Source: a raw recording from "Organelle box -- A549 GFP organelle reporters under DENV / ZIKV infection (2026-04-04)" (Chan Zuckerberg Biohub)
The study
Live A549 human lung adenocarcinoma cells, each well carrying one GFP-tagged organelle marker, were imaged in 3D every 6 h on a spinning-disk confocal, either uninfected or infected with Dengue or Zika virus. The GOLGA2 line has two wells per condition, with 18 fields per condition.

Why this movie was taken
It is one field of many (Dengue, well B2), collected so organelle appearance can be compared between conditions over time; it was not chosen for what it shows. Left panel: GFP-tagged GOLGA2, a Golgi apparatus marker, as the archive's maximum projection, which may not span the whole cell depth; it is reduced in size and shown at gamma 0.7 with fixed contrast, and the brightest parts can saturate. Right panel: label-free phase of the same field, one plane, reconstructed from brightfield. 0.352 µm per pixel. Five frames at 0, 6, 12, 18 and 24 h after the first frame; virus was added a few hours before filming, exact delay and dose not given. No channel reports which cells are infected. Cells can move, divide or detach unseen between frames; bleaching, drift and focus are uncorrected. Fields of one well may overlap and are not independent replicates.

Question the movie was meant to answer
Do the distribution and brightness of the Golgi marker, and the cells' appearance in phase, change over 24 h in a Dengue-infected well, and if so how and when?

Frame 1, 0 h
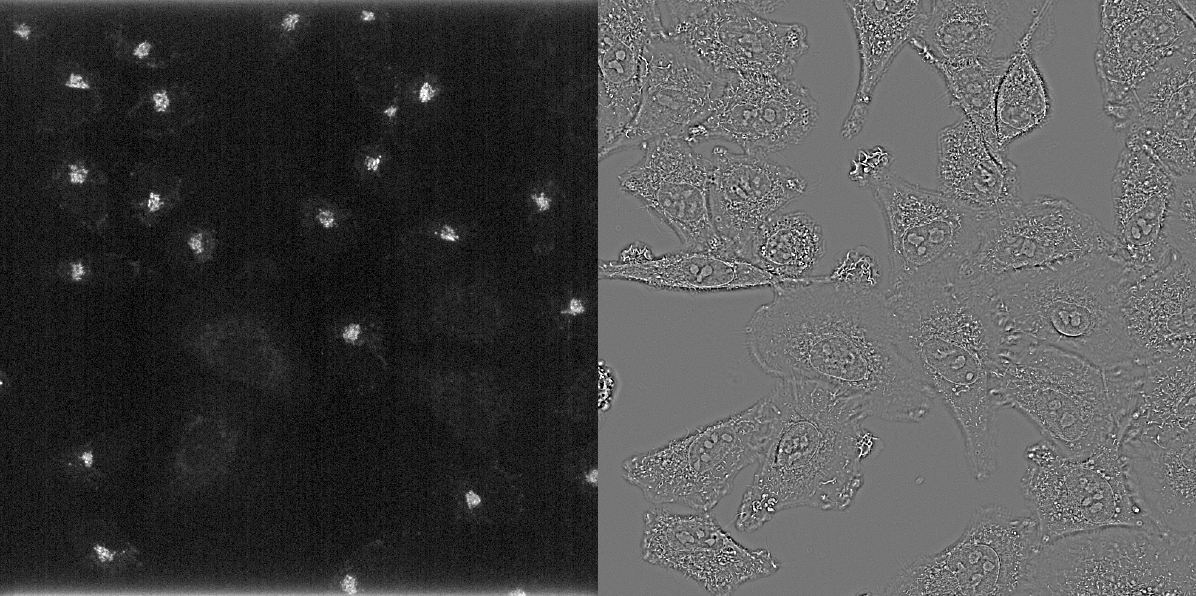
These A549 lung epithelial cells carry GFP on GOLGA2 (GM130), a matrix protein of the cis-Golgi, where cargo arrives from the ER. GM130 helps tether incoming vesicles and link stacks into a ribbon, which dynein normally gathers along microtubules near the centrosome. Dengue depends on this route: in other work, its RNA replicates on remodelled ER, virions bud into the ER lumen, and they mature through the Golgi, where furin cleaves prM. The experiment asks whether infection alters the Golgi's compactness, position or marker level.

A few hours after virus addition, the Golgi looks intact in most marker-positive cells: each has a single compact cluster, and its mottled, knotted texture fits a folded ribbon. A few send faint strands outward, possibly tubules or trafficking carriers. Several large, flat cells in the middle and lower field have only a weak haze around the nucleus; they may express little tagged protein, with autofluorescence contributing, so dispersal cannot be assumed.

In phase, most cells are spread and adherent with clear nuclei and nucleoli, leaving open substrate. A few small, granular clumps are probably dying cells or remnants, present already and not attributable to Dengue. Which cells are infected is unknown, so this frame serves as an early reference, not an uninfected baseline.

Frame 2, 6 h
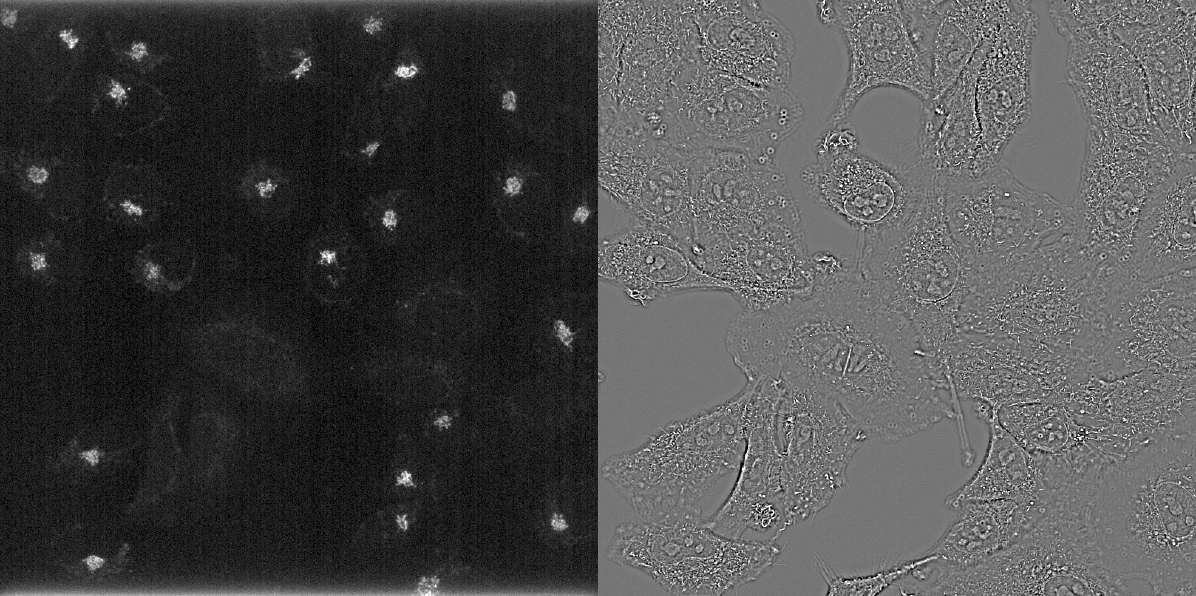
The Golgi stays gathered in most GOLGA2-positive cells as they crawl and rearrange, so this interval shows no field-wide dispersal. Nearly every bright cell keeps one compact, knotted cluster, suggesting that microtubule-based gathering still works. The clearest exceptions are two cells about 60 µm apart, not touching: one has a dimmer, looser cluster and a faint arc partly around its nucleus, and the other has a small separate piece beside its main cluster. They could reflect early infection, but normal ribbon remodelling, focus or an unseen division would also explain them. Similar faint arcs lie around a few other nuclei; they may be stretched Golgi elements or weak marker on other perinuclear membranes.

In phase, cells have shifted, with fresh contacts closing some gaps. Two small, adjacent cells toward the lower right, each with its own Golgi, may be daughters, though no division was caught. The large, flat cells keep only their haze, supporting low marker expression over recent dispersal. There is no sign of widespread rounding or death.

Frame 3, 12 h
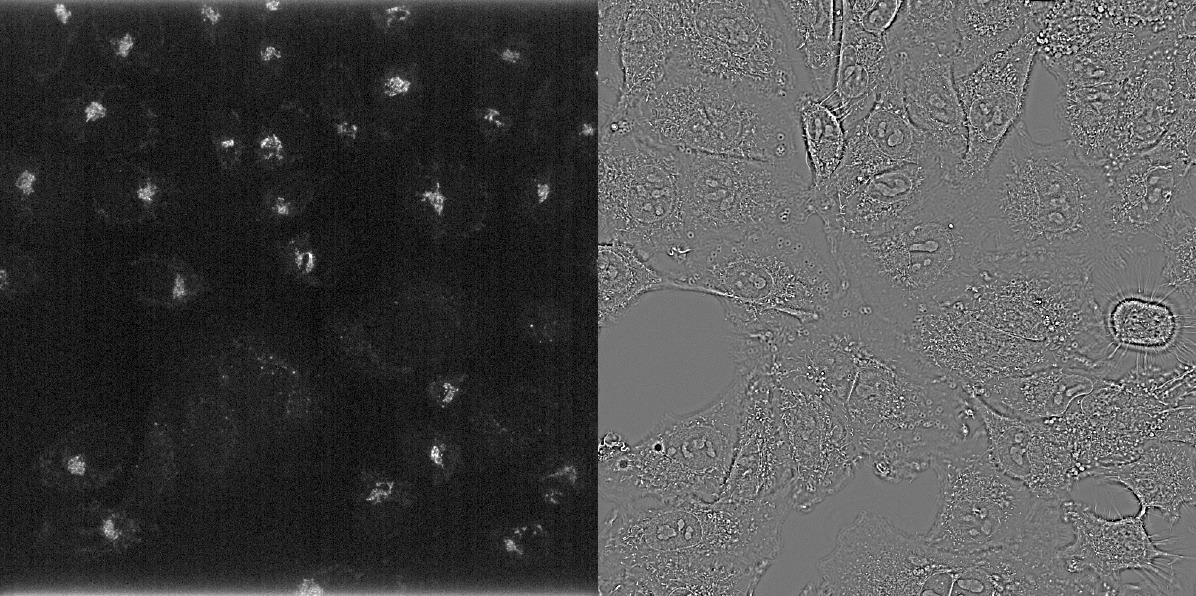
One cell at the right has rounded up, almost certainly to divide, and its Golgi has come apart. In phase it is compact and sharply edged, with radiating retraction fibres still anchored to the substrate, while GOLGA2 shows only faint haze and a few puncta there. A compact Golgi lay at nearly the same place at 6 h, probably the same cell's. In other work, mitotic CDK1 phosphorylates GM130, which keeps p115 from binding and lets the ribbon break into vesicles (PMC6754406). This dispersal therefore needs no viral explanation.

Elsewhere the Golgi stays beside the nucleus, but its ribbon is starting to loosen: about a third of clusters now have a ragged or split outline, against almost none at 6 h. One forms a split loop, others break into short pieces. Ribbon remodelling and recent division could contribute, but in uninfected fields filmed the same way fewer than a tenth of clusters look like this at 12 h, so an early effect of infection is plausible.

The large, flat cells now show scattered puncta within their haze, perhaps small Golgi elements or autofluorescent lysosomes. Cells have also spread or moved into much of the open substrate, without widespread death.

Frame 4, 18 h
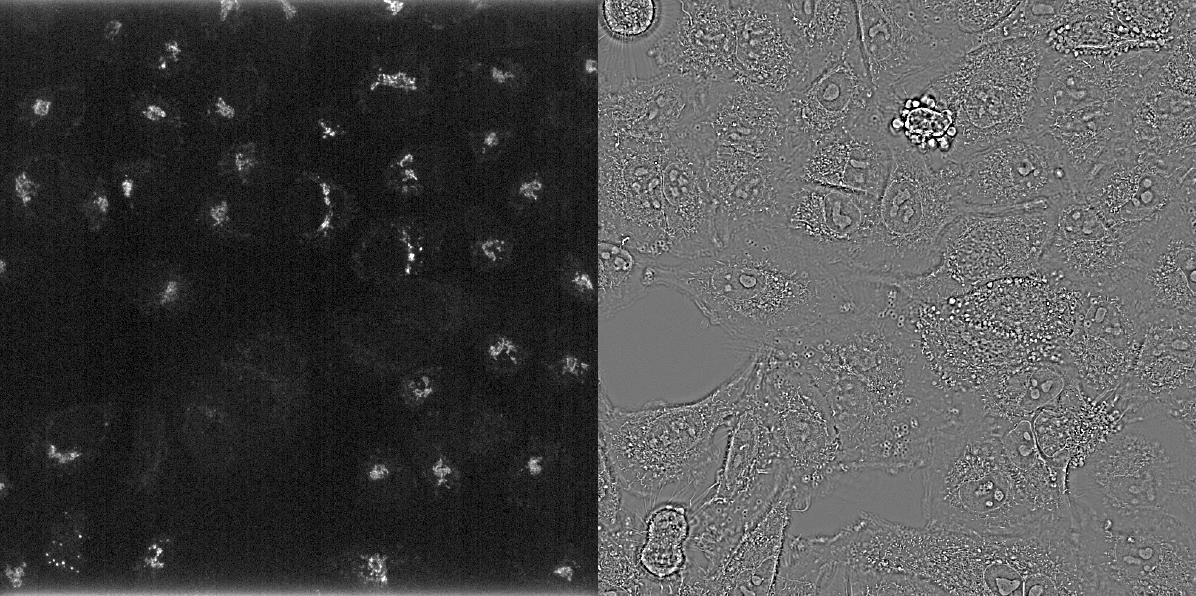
The Golgi is loosening across much of the field while staying beside the nucleus. About half the clusters now have an open or broken outline, up from a third at 12 h. The extremes are two neighbouring cells whose GOLGA2 forms a beaded chain, about 20 µm long, along one side of the nucleus, a third with a broad band, and another with separate pieces. Single stretched or arced Golgi also occur in uninfected cells, so no one cell can be called infected. The field-wide change is harder to dismiss: two other Dengue fields, including one from the second Dengue well, show it at 18 h, while three uninfected fields stay compact despite similar crowding. In other work, Dengue-infected BHK-21 and Vero cells have an expanded GM130 pattern, and NS1 expression alone can cause it (PMC8648732); infection is therefore a likely contributor here.

Division explains other changes. The cell rounded at 12 h is gone, and two clusters near its former position may be its daughters' rebuilt Golgi. At lower left, a pinched, rounded cell appears to be in cytokinesis, with GOLGA2 still in scattered puncta. Another rounded cell at the upper left corner, lacking a clear Golgi, is probably mitotic.

One cell is blebbing, probably apoptotic, with a small, broken cluster at its position; in other work, caspases cleave several golgins (PMC4635215). The flat cells' puncta have largely faded, so they were transient or focus-dependent.

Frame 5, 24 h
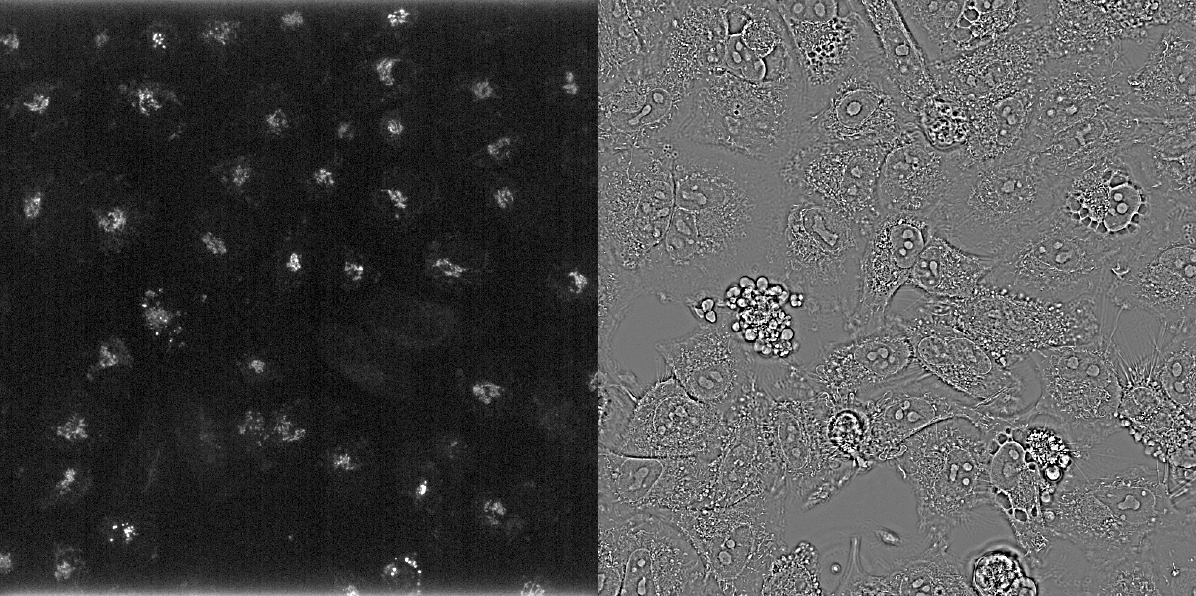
The Golgi remains beside the nucleus in most cells, but it has not recovered its early compactness: nearly half the clusters are still ragged or broken. A few cells die and their Golgi breaks up with them. A blebbing, probably apoptotic cell left of centre lies close to where a spread cell had a hazy cluster at 18 h, probably the same cell. Its GOLGA2 is now central haze plus bright puncta, some apparently in blebs. A rounded, granular cell at the lower edge, also probably dying, has an arc of fragments. The cell blebbing at 18 h is probably now a compact remnant with faint marker.

The two beaded chains are no longer seen. Compact clusters near their former positions, two in small adjoining cells, suggest re-gathering or division, though the cells cannot be followed across the gap. Around the former cytokinetic pair, cells are spread and have clusters again, one of them as coarse blobs.

Clear vacuoles, several micrometres wide, have appeared in several cells, some ringing the nucleus. Their Golgi varies, from a compact cluster to scattered puncta. The clear contents fit swollen ER or endosomes better than engulfed corpses, and in other work Zika, a relative, drives ER-derived vacuoles (PMC9555206). Two other Dengue fields also have vacuolated and blebbing cells at 24 h; three uninfected fields show no such vacuoles and little death. Infection is therefore the likeliest cause, though not shown in any single cell.

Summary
GM130 (GOLGA2) helps tether vesicles and link cis-Golgi stacks into a ribbon, which dynein normally gathers near the centrosome. In other work, Dengue virions mature through this organelle. At 0 and 6 h, nearly all brightly labelled A549 cells hold one compact juxtanuclear Golgi, while a few large, flat cells show only haze. By 12 h about a third of clusters are ragged or split, and one cell rounded for division has only faint marker and a few puncta. At 18 h about half the clusters are open, two neighbouring cells carry beaded Golgi chains, a probable cytokinetic pair has scattered puncta, and one cell is blebbing. By 24 h the chains are no longer seen and spread cells near the former pair have clusters again, but nearly half the Golgi remain loose, though still juxtanuclear. Meanwhile the number of clusters rises from about 20 to 40 and cells fill much of the open substrate, through division and probably migration. Several dying cells and large vacuoles are evident at 24 h, some dying cells with fragmented Golgi.

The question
Largely yes for when and how; only indirectly for why. The Golgi's distribution changes: compact at 0 and 6 h, loosening from 12 h, most open at 18 h and still loose at 24 h, without leaving the nucleus's side. Full scattering is seen mainly in dividing or dying cells. Two other Dengue fields, including one from the second well, loosen similarly by 18 h (about half of clusters), whereas in three uninfected fields about a tenth are loose at 18 h despite similar crowding. Signal per cluster falls by about a third over 24 h, but it falls as much in two of the three uninfected fields, so the dimming is not specific to Dengue and may reflect bleaching, saturation of the early clusters or smaller daughter Golgi. In phase, cells become denser, divide (12, 18 h), and show blebbing, rounding and vacuoles (18, 24 h). At 24 h vacuoles and blebbing recur in the other Dengue fields, while the uninfected fields lack the vacuoles and show little death. Infection is therefore the likeliest cause of the loosening, vacuoles and much of the death, but infected cells are unmarked, each condition has only two wells, and fields of one well are not independent.

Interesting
1. Several cells at 24 h contain large, clear vacuoles, and their Golgi ranges from compact to scattered. They could be swollen ER, as reported for Zika (PMC9555206), or endosomes; engulfed neighbours fit less well, since the contents are clear. The vacuoles and their recurrence in other Dengue fields are clear; their origin is a guess. LAMP1, ER and membrane dyes with viral E or NS3 staining would separate these.

2. The Golgi loosens in about half the cells rather than dispersing. In other work, Dengue infection expands the GM130 pattern, and the secreted viral protein NS1 is sufficient (PMC8648732), so heavy secretory traffic may be unfolding the ribbon. Confidence is good that Dengue fields differ from uninfected ones, low on mechanism. The two beaded chains at 18 h may be its extreme or a normal stretch, since single stretched Golgi also occur without virus. NS1 staining cell by cell, and imaging every 10 minutes with tubulin and DNA markers, would test this.

3. Two abutting large cells right of centre, weak in GOLGA2, are packed with refractile granules at 18 h; two matching faint hazes lie there from early on. The granules could be lipid droplets, lysosomes or lamellar bodies. Similar granular cells occur in uninfected fields, so they are probably not a Dengue effect. BODIPY, LysoTracker and endogenous GM130 staining would identify them and show whether their Golgi is merely unlabelled.

